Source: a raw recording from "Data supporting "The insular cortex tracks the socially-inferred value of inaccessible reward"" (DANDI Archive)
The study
Male mice learned that a cue predicts a chocolate milkshake, then on separate days got the cue with the reward out of reach while three, one or no other mice could get it. Each session was followed by a test with innocuous and painful stimuli. The authors ask how the insula represents a reward only others can reach, and whether exclusion changes responses to pain.

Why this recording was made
It is one of many sessions, not chosen for its content and possibly uneventful. Here one other mouse can get the reward. Awake wild-type C57BL/6J male Cage20-M1, intermediate rank; anterior insular cortex, one-photon miniscope through a GRIN lens. GCaMP7f brightens when neurons are active. Left: fluorescence. Right: dF/F of the same field against each pixel's 25th percentile in this clip, -6.5% (black) to +53.1% (white). The clip covers 0 to 59.7 s, starting 29.0 min into a 57 min recording; 200 frames, about 0.3 s apart, each averaging 3 raw frames. Cue times and scale are unknown. The stored movie was motion-corrected, 8-bit and apparently spatially filtered: dF/F is only relative, and dark halos may be artefacts.

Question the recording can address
Which parts of the field change in fluorescence during this minute, when, and do they change together or separately?

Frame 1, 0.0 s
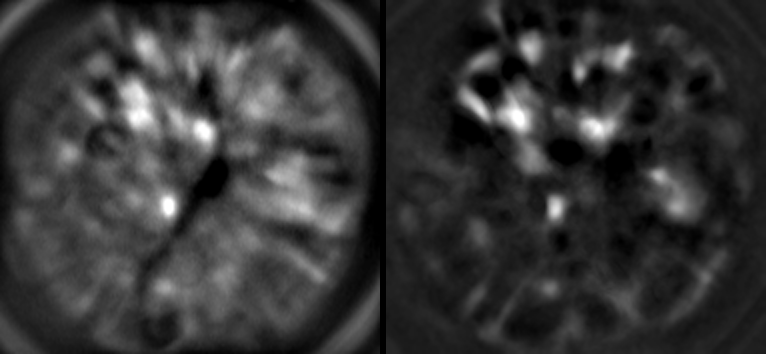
The anterior insular cortex of this awake mouse combines taste and visceral input with signals about motivation and social context; in other work some agranular insula cells switch on and a few switch off during social contact, intermingled in one field [PMC7529241], and the region also contributes to pain. Its labelled neurons carry GCaMP7f: spiking opens voltage-gated calcium channels, calcium binds the sensor, and fluorescence climbs quickly. In mouse visual cortex it then usually halves in a few tenths of a second and at most in about 1.2 s [PMC10060165]. A glow that lasts longer could mean repeated firing, but also slow calcium clearance or blurred neuropil. Blood vessels supply the tissue; the unlabelled, branching dark trunk through the field is probably one of them, its haemoglobin absorbing light. The session asks how this network represents milkshake that one other mouse can reach and this mouse cannot, though cue times here are unknown.

As the clip opens, the population is already active, and unevenly so. Several compact clusters on one side of the field, near the upper end of the vessel, stand far above their own quiet level, along with a small isolated source beside the trunk and a broader patch across it, while much of the remaining tissue sits near baseline. The compact spots are probably somata or small groups of them; the broader glow may be out-of-focus cells or neuropil. The dark pockets between them may be filtering halos or cells below their own reference level, so they are not evidence of inhibition.

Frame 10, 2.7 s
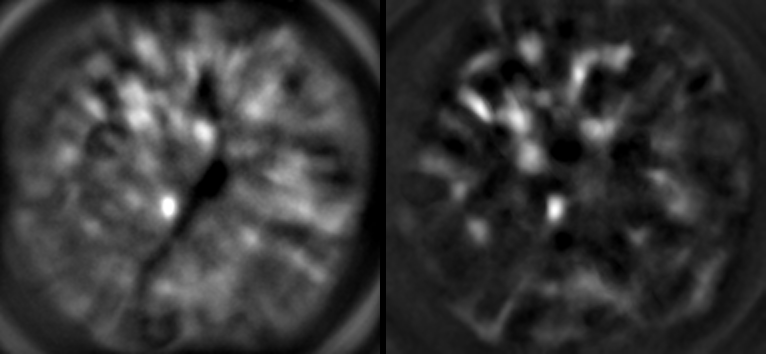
The active population is reshuffling rather than rising or falling as one. The upper part of the cluster that began strongest and the cluster beside the upper vessel dim gradually over the interval, as does the broad patch across the trunk, whereas the same cluster's lower part brightens by about half until roughly 1.5 s. The fades outlast a single GCaMP7f transient, so firing may be dwindling, but calcium that clears slowly after an earlier burst would fade the same way. Meanwhile the elongated source at the cluster's outer edge brightens by about 1 s, and the isolated source beside the trunk strengthens until about 1-2 s, then eases slightly. A source near the vessel's upper end jumps between about 0.6 and 1.8 s and then levels off, a quick rise more typical of a burst of firing, and weaker ones on the outer flank join from about 1 s onward.

Neighbours moving in opposite directions suggest that separate subsets are driven at different times, although spatial filtering can exaggerate such opposition and can remove a brightness change common to the whole field. The vessel stays put, so sideways movement explains little, although a small focus shift could contribute to the changing faint bands along the lower rim. Nothing here ties the turnover to a cue.

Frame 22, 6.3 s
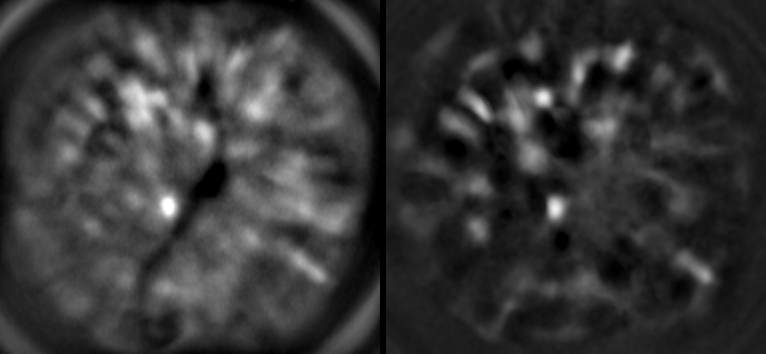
The active population keeps turning over, with new members joining as earlier ones wane. A small round source between the main cluster and the vessel's upper end, weak at first, climbs from about 4 s and is among the strongest by 5.7-6.3 s. GCaMP7f rises much faster than this, so the cell is probably firing repeatedly; whether its rate is increasing cannot be told, because steady firing would also sum into a ramp if calcium clears slowly. Across the vessel, an elongated source near the lens edge emerges at about 4-4.5 s, peaks around 5.7 s, then eases. Its radial stretch may be off-axis GRIN aberration of a soma rather than a real process.

The main cluster slowly fades, while the isolated source beside the trunk dips by about a fifth and regains much of it by 6.3 s. The hooked source near the upper vessel now separates: one arm dims as its far end brightens by 6.3 s, so it probably contains at least two independently driven units. The faint lower-rim bands also weaken, perhaps partly through focus. These staggered changes favour separate subsets over a shared surge.

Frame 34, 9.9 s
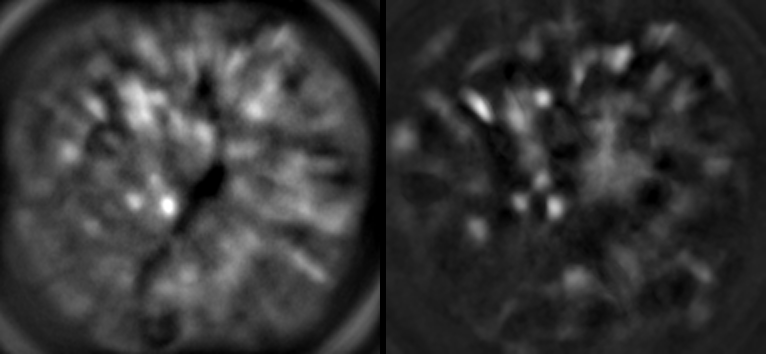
Activity is gathering around the isolated source beside the vessel trunk. A second compact source, probably a soma, appears on the side away from the vessel at about 7-7.5 s, wavers, then strengthens by 9.9 s. The tissue between this pair and the main cluster starts to brighten at nearly the same time, but more slowly, and stands out as a third compact source only by about 8.4-8.7 s, so these two may share some input. Meanwhile the original source weakens modestly and the nearest part of the main cluster keeps fading, so proximity does not impose shared timing. The elongated source at the cluster's outer edge dims until about 7.5-7.8 s, then rebounds by 8.7-9.3 s, consistent with renewed firing, while its outer neighbour declines. The elongated source across the vessel also fades.

Across the trunk, a smooth glow spreads from about 8.7 s as the compact patch above it dims. Its breadth suggests neuropil or out-of-focus neurons, although changed blood absorption or focus beside the vessel could contribute.

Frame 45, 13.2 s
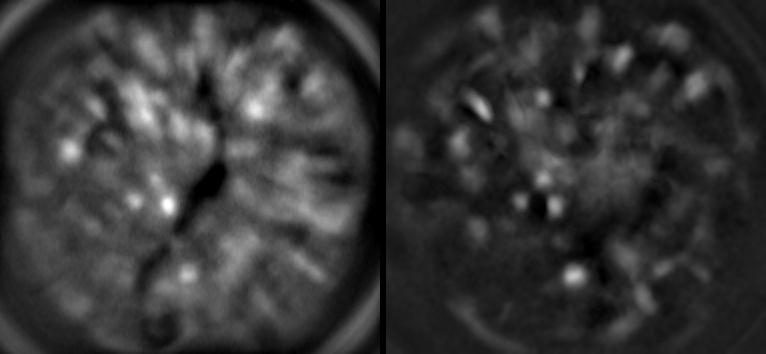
Activity is shifting toward a different set of neurons on both sides of the vessel. Beside the lower trunk, a compact source that is already climbing as the interval opens nearly doubles to its height near 12 s, when it becomes the strongest in the field, and is still strong at 13.2 s. A rise this long is far slower than GCaMP7f's, so what is probably one soma has been firing repeatedly. On the opposite flank, a source outside the main cluster brightens from about 12 s, and another near the lens edge across the vessel follows at 12.6-13.2 s, so recruitment remains staggered.

The elongated source at the cluster's outer edge resumes its decline and the round source near the upper vessel dims, while the three sources beside the trunk persist, somewhat weaker. The diffuse glow across the trunk crests around 10.5-11 s, then loses nearly half its height by 13.2 s. Several compact neighbours decline over the same seconds, so its timing does not set it apart; it still could be neuropil, out-of-focus cells or a blood-flow effect. Faint lower-rim arcs return alongside new patches at the opposite rim, so a small focus or position shift may contribute there.

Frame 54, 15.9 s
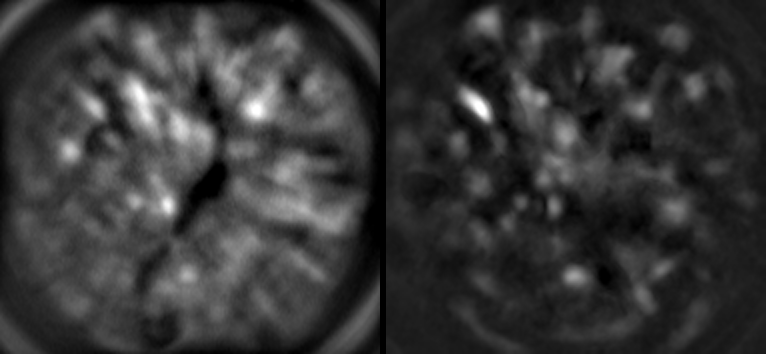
The active set turns over again, with one source taking the lead and others joining over about two seconds. The elongated source at the main cluster's outer edge, at a low around 13.8 s, recovers sharply, leads the field from about 14.4 s and climbs until 15.6-15.9 s. This second rebound suggests recurring episodes of repeated firing rather than one long response. A patch within the cluster and a compact source across the vessel take a first step up by about 14 s and a second from about 15 s, when a round source between the cluster and the vessel also strengthens.

Meanwhile the group beside the trunk and the source beside the lower trunk fade gradually, so the rise is not shared by all. The dark pocket between the trunk pair fills in as both dim; a weakening filtering halo would do this, as would a cell there starting to fire. The rim arcs change little, so there is no clear sign of a focus shift behind the late rises.

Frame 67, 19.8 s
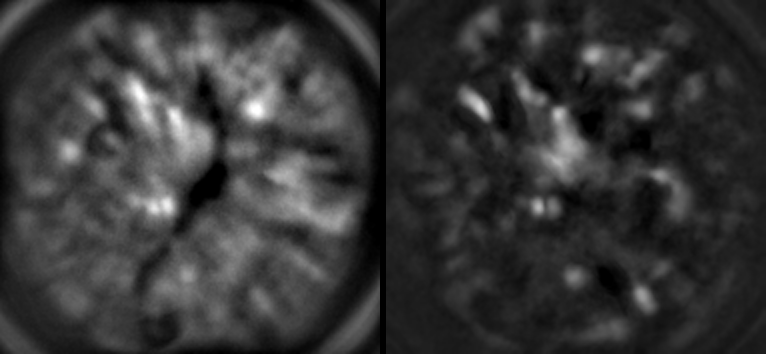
Different neurons take over on both sides of the vessel as the elongated source at the cluster's outer edge declines steadily, its second rebound ending. Beside the trunk, a compact source appears from about 16.5 s in the dark pocket between the existing pair. It matches its vessel-side neighbour by about 18.6 s and clearly exceeds it by 19.8 s, probably one soma firing repeatedly.

Between the cluster and upper vessel, the round source gives way to a broader wedge with a distinct upper tip from about 18 s, probably a newly active cell over neuropil or out-of-focus neurons. Across the vessel, one compact source brightens by 17.1 s, as does another near the lower flank; both persist, the first already easing. Farther up, a diffuse patch resolves into separate spots from 18.6 s. The faint rim signals go their own ways, the flank arc and the patch at the opposite rim fading as the lowest band strengthens, so no single focus change accounts for the new sources.

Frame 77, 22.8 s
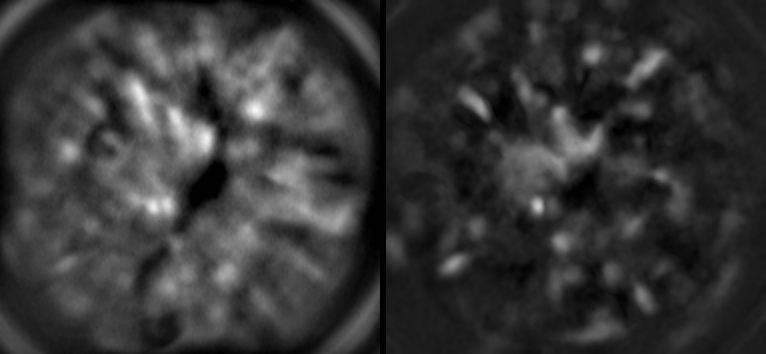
Activity spreads into the previously quiet tissue around the lower trunk. An elongated source on the outer flank starts at about 20 s and climbs until roughly 22 s, while several compact sources join from 21.3-21.9 s on both sides. This looks like more staggered recruitment, but returning rim arcs mean a focus shift may contribute. One new source lies in the tissue immediately beside the trunk, whose dark core stays intact, and is still brightening at 22.8 s, so it is more likely a neuron at the vessel's edge than a change in blood absorption.

Near the upper vessel, the wedge's lower part peaks around 20.7 s and then fades, while a smooth glow spreads away from the vessel from about 21.3 s, probably neuropil or out-of-focus cells. An arm also forms along the vessel edge as the adjoining lumen darkens, which could reflect vessel movement or dilation rather than firing. In the trunk-side pair, the vessel-side source fades while its partner stays bright, so even these neighbours follow separate courses.

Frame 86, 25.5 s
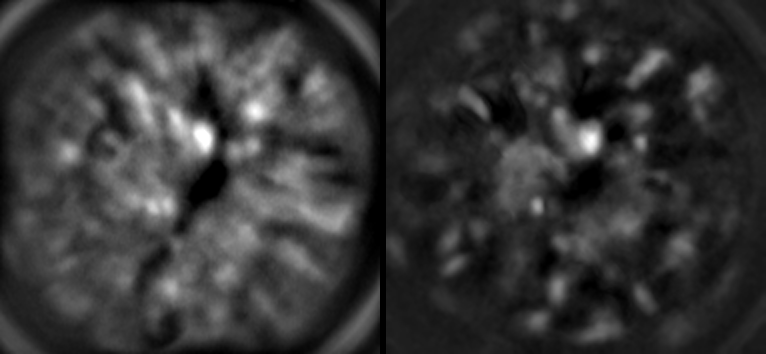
One source now dominates the field: beside the upper vessel, the arm I attributed possibly to vessel movement or dilation rounds up into a compact spot that climbs from about 22.8 s through 25.5 s. That growth and compact shape make vessel movement alone less likely and probably reflect a soma firing repeatedly. Whether its rate is increasing cannot be told, because steady firing also sums into a ramp when calcium clears slowly. The adjoining wedge dims slightly, so the two are probably separate units. Across the vessel, a smaller source emerges from 23.4 s but levels off by about 24.6-24.9 s; the dark pocket between them may be a filtering halo.

Recruitment elsewhere stays staggered: a source beside the lower trunk strengthens by 23.7 s, a patch near the lens edge across the vessel appears around 24.6 s, and another lower on that flank follows at 25.2-25.5 s. Meanwhile the source at the trunk's edge fades, as do the outer-flank source and the bright trunk-side cell. A faint, broader glow across the trunk persists, perhaps neuropil or out-of-focus neurons.

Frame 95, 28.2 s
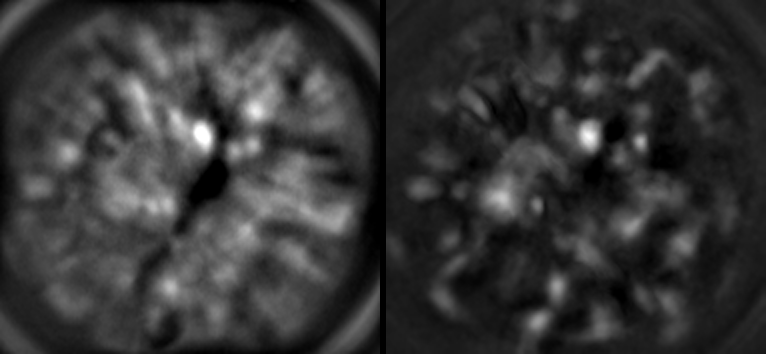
Activity concentrates within the smooth glow beside the vessel: its lower outer part brightens from about 26.4 s and keeps climbing through 28.2 s, while the upper part persists more weakly. This uneven growth argues against a uniform blood-flow or focus effect across the glow. Its soft edge suggests one or more neurons slightly out of focus, probably firing repeatedly against a neuropil background.

The dominant soma beside the upper vessel stops climbing but stays bright, so its firing is probably sustained. The dark areas along the neighbouring vessel become less pronounced, perhaps through changing blood absorption or filtering halos.

Recruitment remains staggered toward the outer flank: one small source appears by 26.4 s and later weakens, whereas its neighbour nearer the lens edge emerges around 27.3 s and strengthens by 28.2 s. Across the vessel, a small source joins from about 27.3 s and a patch sharpens within the diffuse glow, while the elongated source near the upper edge dims.

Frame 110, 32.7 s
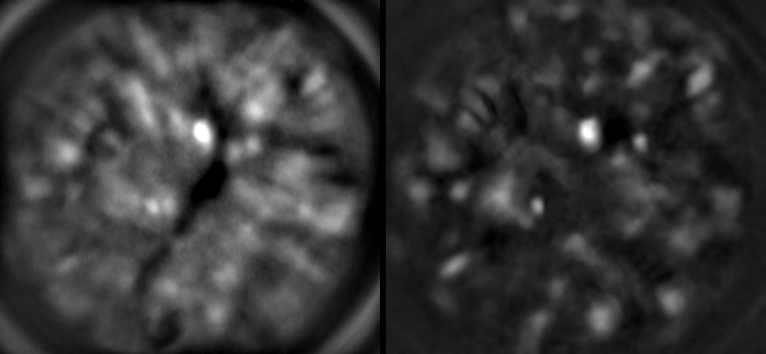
The network hands activity from the broad glow to compact neighbours, while the leading site holds its output. The glow beside the vessel crests near 28.8 s and loses about a third of its height over 4 s, whereas the small source on its vessel side strengthens by 29.7 s and stays bright until about 31.8 s. Their opposite courses argue against shared blood-flow or focus control; the slow fade may be waning firing in out-of-focus neurons or neuropil, or simply slow calcium clearance.

The source beside the upper vessel stays brightest throughout, for longer than signals here usually take to halve, so its firing is probably sustained. Its bright centre, however, slides along the vessel edge by about 40% of its own width between 25.5 and 31.5 s while the vessel keeps its place, so two overlapping cells taking over from one another would also fit. Its adjoining dark pocket persists, consistent with a filtering halo.

Elsewhere recruitment is still staggered. An elongated source on the lower outer flank rises from 29.7 s, peaks near 31.2 s and eases. A source near the lens edge across the vessel climbs from about 31.2 s and remains strong, while another beyond the lower trunk strengthens by 32.7 s as the older source beside that trunk fades.

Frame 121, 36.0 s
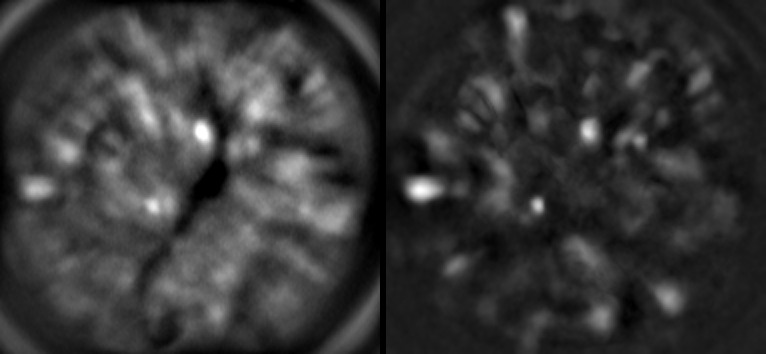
The lead passes from the source beside the upper vessel to a neuron on the outer flank, probably the one near the lens edge that joined around 27 s. That source climbs from about 33.3 s, draws level at 35.1 s and is the strongest in the field from about 35.4 s, consistent with repeated firing, while its inner neighbour fades. The former leader holds until about 34 s, then dims without returning to its quiet level. The dark pocket beside it fills in as it dims, and new dark margins flank the rising source, which fits filtering halos, although a source just across the vessel starts up at the same moment and could fill the pocket too.

Several sites on both sides of the vessel step up within about a second at 34.2-35.1 s: the compact trunk-side source, which jumps by nearly half, the source across the upper vessel, one inside the outer flank and an elongated one at the upper rim. This is a small cluster of onsets, possibly from a common input, but the whole image also shifts very slightly at 34.5-34.8 s, so movement of the brain against the lens could accompany or add to it. The glow beside the trunk keeps weakening and narrows to a band, a patch across the vessel follows by 36.0 s, and the source beyond the lower trunk eases, so turnover continues without a field-wide surge.

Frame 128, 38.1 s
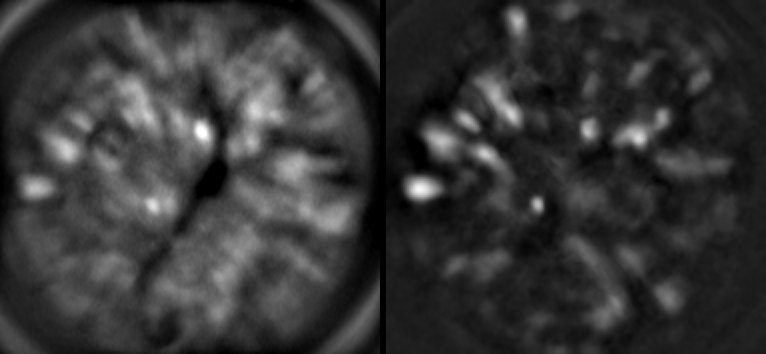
Several neighbouring units on the outer flank now strengthen over the same two seconds, the nearest thing yet to a local shared rise. The patch beside the leading neuron climbs first, by 36.6 s, with a small elongated source next to it. The inner end of a longer source farther up gains most from 37.2 s and is still rising at 38.1 s. The fading band also splits: its lower part keeps dimming while its outer end condenses into a bright spot, so it probably contained at least two units. Overlapping input could recruit these neighbours, but their peaks and onsets differ, and a small focus change could add to the rise.

The leader stays strong, while the soma beside the upper vessel wanes further and the trunk-side source eases slightly, so the rise is selective. Across the vessel, a paired source and its neighbour also strengthen, from about 36.3-36.9 s, so the rise is not confined to one flank. Even so, only about one source in eight starts upward together here, a coincidence that independently timed units would often produce. The source beyond the lower trunk keeps fading.

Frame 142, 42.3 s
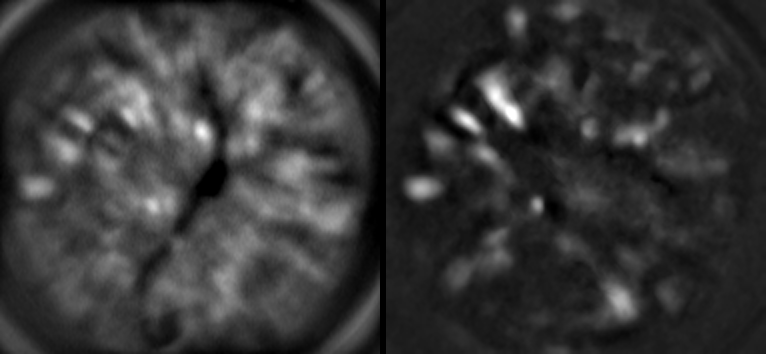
The local shared rise on the outer flank splits: two elongated sources pull ahead while their neighbours wane. The small elongated source and the inner end of the longer one above it keep climbing together and by 40.5 s are the strongest in the field, so they may share an input. They are not alone: the compact source across the upper vessel, on the other side of the field, rises with them and is level with the leaders at 39.3-39.6 s before easing. The small elongated source then eases slightly, while the longer source stays strong and its outer part overtakes the inner by 41.4-42.3 s. It probably holds two units, or one soma stretched by lens aberration over nearby neuropil.

The former leader near the lens edge fades gradually, as do the patch beside it and the condensed outer end of the old band. A halo around the brightening pair could exaggerate the patch's loss, but hardly that of the more distant leader. The sources beside the upper vessel and trunk also weaken. A broad patch between the longer source and the upper vessel begins to brighten from about 41 s.

Across the lower trunk, one compact source grows from about 38.7 s, peaks near 40.8 s and eases slightly, as the streak leading to it fades, so these too are probably separate units.

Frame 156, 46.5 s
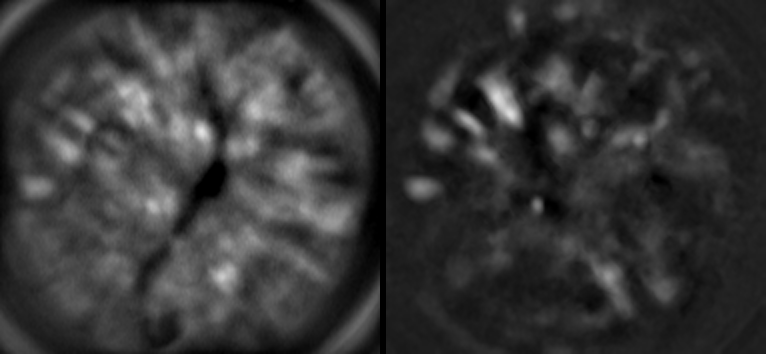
The two elongated sources that led the outer flank now wane, and activity passes to weaker units elsewhere. The small one and the inner end of the longer one each lose over a third, while the longer one's outer part loses only about a fifth, which supports two units over one stretched soma. As they fade, the broad patch between the longer source and the upper vessel brightens until about 43.5 s, stays among the strongest signals near 45 s and then eases; its soft outline suggests out-of-focus neurons or neuropil. The patch beside the smaller source rebounds briefly, peaking near 44.1 s and falling back by 46.5 s, so a weakening halo may contribute, along with renewed firing. An outer source nearer the rim grows by 43.5 s and holds.

Between the cluster and upper vessel, a round source appears faintly near 44.4 s and strengthens by 45.9-46.5 s, probably a soma starting to fire repeatedly. The strip between it and the longer source darkens meanwhile, as overlapping halos could do.

Across the lower trunk, the compact source fades while the streak leading to it returns from about 44.4 s and brightens most at its vessel-side end, again favouring separate units. A neighbour farther out joins by 46.5 s, as the lower outer-flank source fades and the trunk-side soma weakens.

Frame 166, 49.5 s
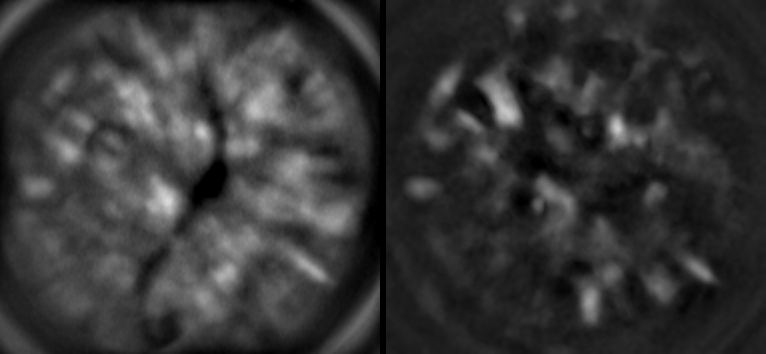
Several separated units join one after another within about a second and a half. From about 46.8-47.1 s, sources beyond the lower trunk and near the lens edge, a compact source across the upper vessel and a curved band beside the trunk-side soma begin to climb; a small source in formerly dark tissue across the vessel follows only at about 48 s. Most are still rising at 49.5 s, consistent with repeated firing. A common input reaching them at different delays is possible, but so is independent timing, and no cue is marked.

The rise is selective: the streak across the lower trunk fades by 48.0 s as its new neighbour grows, and the round source near the upper vessel and the smaller elongated outer-flank source wane, while the one nearer the rim strengthens.

The curved band is probably neurons or neuropil. It follows the vessel, but the trunk itself keeps its place, so vessel movement explains it poorly. The dark pocket beside the trunk-side soma switches sides as the band brightens over its old position.

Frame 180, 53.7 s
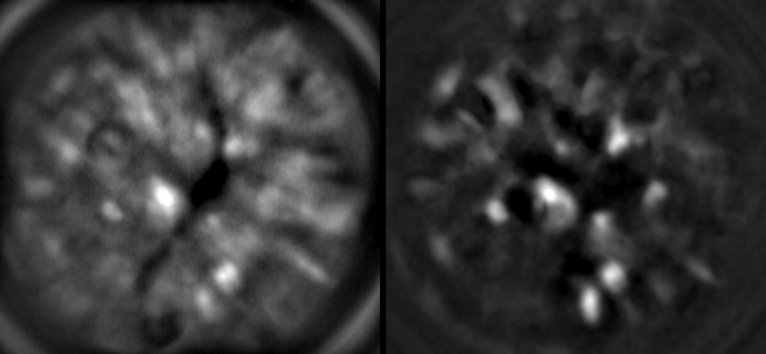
The set that began climbing near 47 s narrows to a centre-weighted group on both sides of the vessel, while peripheral members drop out. The curved band's upper end brightens from about 50.7 s and condenses by 53.1-53.7 s into a compact spot, probably a soma firing repeatedly. Because the trunk stays put and the rest of the band brightens less, vessel movement is an unlikely explanation. The adjoining dark pocket deepens in step, as a filtering halo would, yet a compact source on its far side emerges from 51.6 s and keeps climbing.

Across the lower trunk, the unit nearest the vessel rises by 51.0 s and levels off, while a rounder neighbour climbs from 51.3 s to about 53.4 s. The source beyond it, an early member, keeps climbing throughout and matches it by 53.7 s. The source across the upper vessel dips near 51.0-51.6 s, then rebounds strongly. Meanwhile the lower lens-edge source and a far outer-flank source fade. Overlapping input is possible, but staggered onsets still favour separate units.

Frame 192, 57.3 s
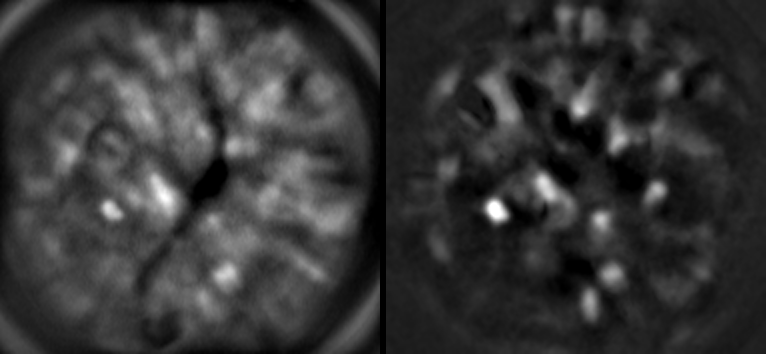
The centre-weighted set breaks up: its two trunk-side neurons part ways while new sources appear toward the upper rim. The unit that condensed from the curved band is at the recording's brightness ceiling until about 55.8 s, so its peak is hidden, and wanes from 56.1 s. Its partner across the dark pocket keeps climbing until about 57 s and is then clearly the strongest in the field, so it probably goes on firing after its neighbour has slowed. The pocket fills in from 56.4 s as the vessel-side unit dims, despite the bright partner. A shrinking halo from that unit fits, though weak renewed activity in the pocket is possible.

Across the lower trunk, the two sources farther down fade gradually, while the unit nearest the vessel strengthens slightly and the one farther out on that flank persists. Near the upper rim, one member of a pair rises from 54.6 s and the other from 56.1 s. A source beside the upper vessel climbs steeply from 56.4 s, along with weaker ones across the vessel and on the outer flank. This near-synchrony may reflect shared input, but rim-weighted changes could also include a small focus or position shift.

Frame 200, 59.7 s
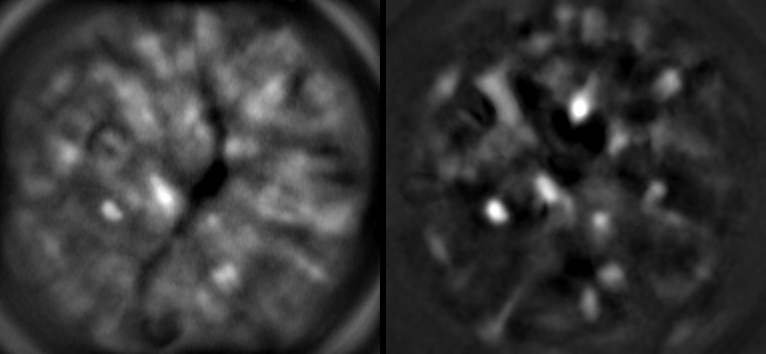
Activity ends the minute centred on one neuron beside the upper vessel: after its first jump it climbs again from about 57.6 s, becomes the strongest source in the field by 58.5 s and crests near 59 s. Two separate steps suggest two bouts of firing, probably in one soma; the level stretch at the end is under a second long, too short to show sustained firing. The dark pocket below it sinks below its usual level, but only loosely in step. A filtering halo may contribute, yet the pocket overlaps the soma that led the field at 25-34 s, so part of the darkness may be that cell returning to rest.

The neighbours keep separate courses. A source near the rim across the vessel strengthens until about 58.5-58.8 s and then eases, while the upper-rim pair and the two lower compact sources across the trunk fade; the unit there nearest the vessel stays nearly level. The bright trunk-side soma wanes slightly as its vessel-side neighbour, still weakening at first, partly recovers by 59.7 s.

A thin streak brightens steadily from about 57.6-58.2 s, diverging from the lower vessel where a faint band lay in the opening seconds. The lumen beside it does not move, so a process, blurred tissue or a slight focus change is more likely than vessel displacement.

Over the minute, local co-recruitment occurs, but staggered turnover dominates; without cue times, its relation to the reward remains unknown.

